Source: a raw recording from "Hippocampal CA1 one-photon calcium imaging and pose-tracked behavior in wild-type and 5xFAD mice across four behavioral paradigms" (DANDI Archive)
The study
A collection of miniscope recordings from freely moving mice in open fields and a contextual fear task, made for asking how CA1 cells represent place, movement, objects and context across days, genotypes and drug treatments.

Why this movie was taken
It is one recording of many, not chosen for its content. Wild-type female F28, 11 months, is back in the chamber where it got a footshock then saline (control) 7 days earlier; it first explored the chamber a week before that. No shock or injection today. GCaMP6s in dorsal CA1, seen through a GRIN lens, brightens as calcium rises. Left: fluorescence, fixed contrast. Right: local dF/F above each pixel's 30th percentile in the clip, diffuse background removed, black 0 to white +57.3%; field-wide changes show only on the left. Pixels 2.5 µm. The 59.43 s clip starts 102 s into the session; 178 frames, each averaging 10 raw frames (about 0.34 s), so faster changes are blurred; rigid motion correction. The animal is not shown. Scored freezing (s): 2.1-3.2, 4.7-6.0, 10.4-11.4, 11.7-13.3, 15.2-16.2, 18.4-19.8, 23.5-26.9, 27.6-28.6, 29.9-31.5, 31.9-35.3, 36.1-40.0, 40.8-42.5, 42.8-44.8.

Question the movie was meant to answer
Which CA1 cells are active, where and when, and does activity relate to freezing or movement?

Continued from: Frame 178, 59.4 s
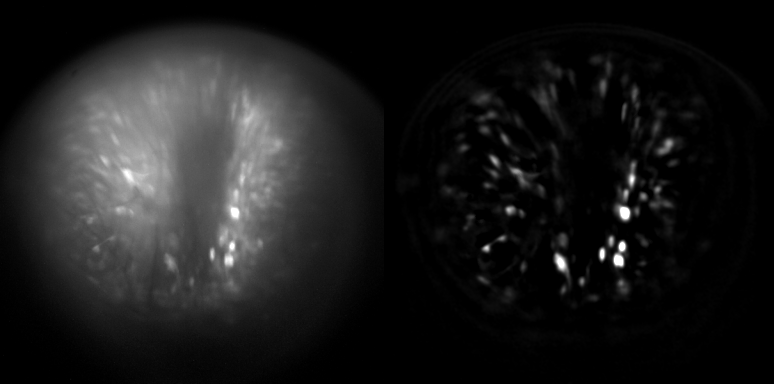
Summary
CA1 pyramidal cells, the probable main source of signal, fire when CA3 and entorhinal input drives them. Spikes, especially bursts, admit calcium, and GCaMP6s reports it with a slow decay that outlasts firing. Until about 45 s, small groups took turns being active while diffuse fluorescence varied by only a few percent. Activity was sparse at 0.0 s. A neighbouring pair rose, faded and rose again by 7.7 s, the upper cell leading by about half a second each time. Several cells joined together from 9.7 s, and a broader group across the dark band rose near 17.8-18.5 s, although tissue shift may have contributed. Further near-synchronous recruitments came within freezes, at 28.2, 32.2 and 43.3 s. The largest change followed the last freeze. From about 46 s, as body motion rose sharply, diffuse fluorescence climbed over the whole field, peaking about 30% higher at 53.7 s, and the area of strongly raised signal grew more than fivefold. Individual cells stood out on this rise: a far-edge cluster by 47.3 s, near-edge somata from 48.0 s, and midway near-edge neighbours by 55.1 s. The field was still about 21% brighter at 59.4 s.

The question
Partly answered. The movie shows which sources are active and when: compact sources on both sides of the dark band, in changing sets. It shows no common freezing switch, since strong onsets occur within freezes (24, 38.9 s) and outside them (48.0, 54.7 s), and before 44.8 s raw source brightness did not differ reliably between freezing and non-freezing. Some cells fire in both states: one near-edge cell during the freezes at 24 and 32.2 s and again from 47.7 s, and one outlying cell at 19.5 and 57 s. Movement does relate to the overall signal: diffuse fluorescence follows the body-motion index over the clip (rank correlation about 0.76, and 0.56 before 44 s), and four other fear-test recordings show the same tendency (0.45-0.79). In other work, CA1 calcium event rates rise from rest to running (PMC10641898), but one-photon diffuse light can also change with focus or blood flow. All scored freezing comes earlier, so behaviour is confounded with elapsed time. Where the mouse was cannot be answered without its position.

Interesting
1. A neighbouring near-edge pair fires twice in the same order, about half a second apart (0.9-1.5 and 6.9-7.4 s), then only the upper cell rises at 9.7 s. They may share input but follow it differently. Confidence is moderate, because there are only two repeats. Demixed traces over the whole session, or two-photon imaging, would test whether the order holds.

2. Fine processes appear with somata and fade first, in raw fluorescence too (20-22, 24-28, 53-55 s). They may be dendrites loaded by bursts; in cortical neurons, GCaMP6s transients are slower in somata than in dendrites (PMC6974354). Confidence is moderate for the teardrop cell and lower elsewhere, because focus shifts also create strands. Two-photon imaging of sparsely labelled cells would show whether each process belongs to its soma.

3. The whole field brightens by about 30% after freezing ends, with strong cells on top. It could reflect CA1 and its inputs engaging with movement, a place visited, or movement-linked optics. Confidence is high that it happens and low for the cause. Aligning whole-session signals to speed and position, with a calcium-insensitive reference channel, would separate these explanations.

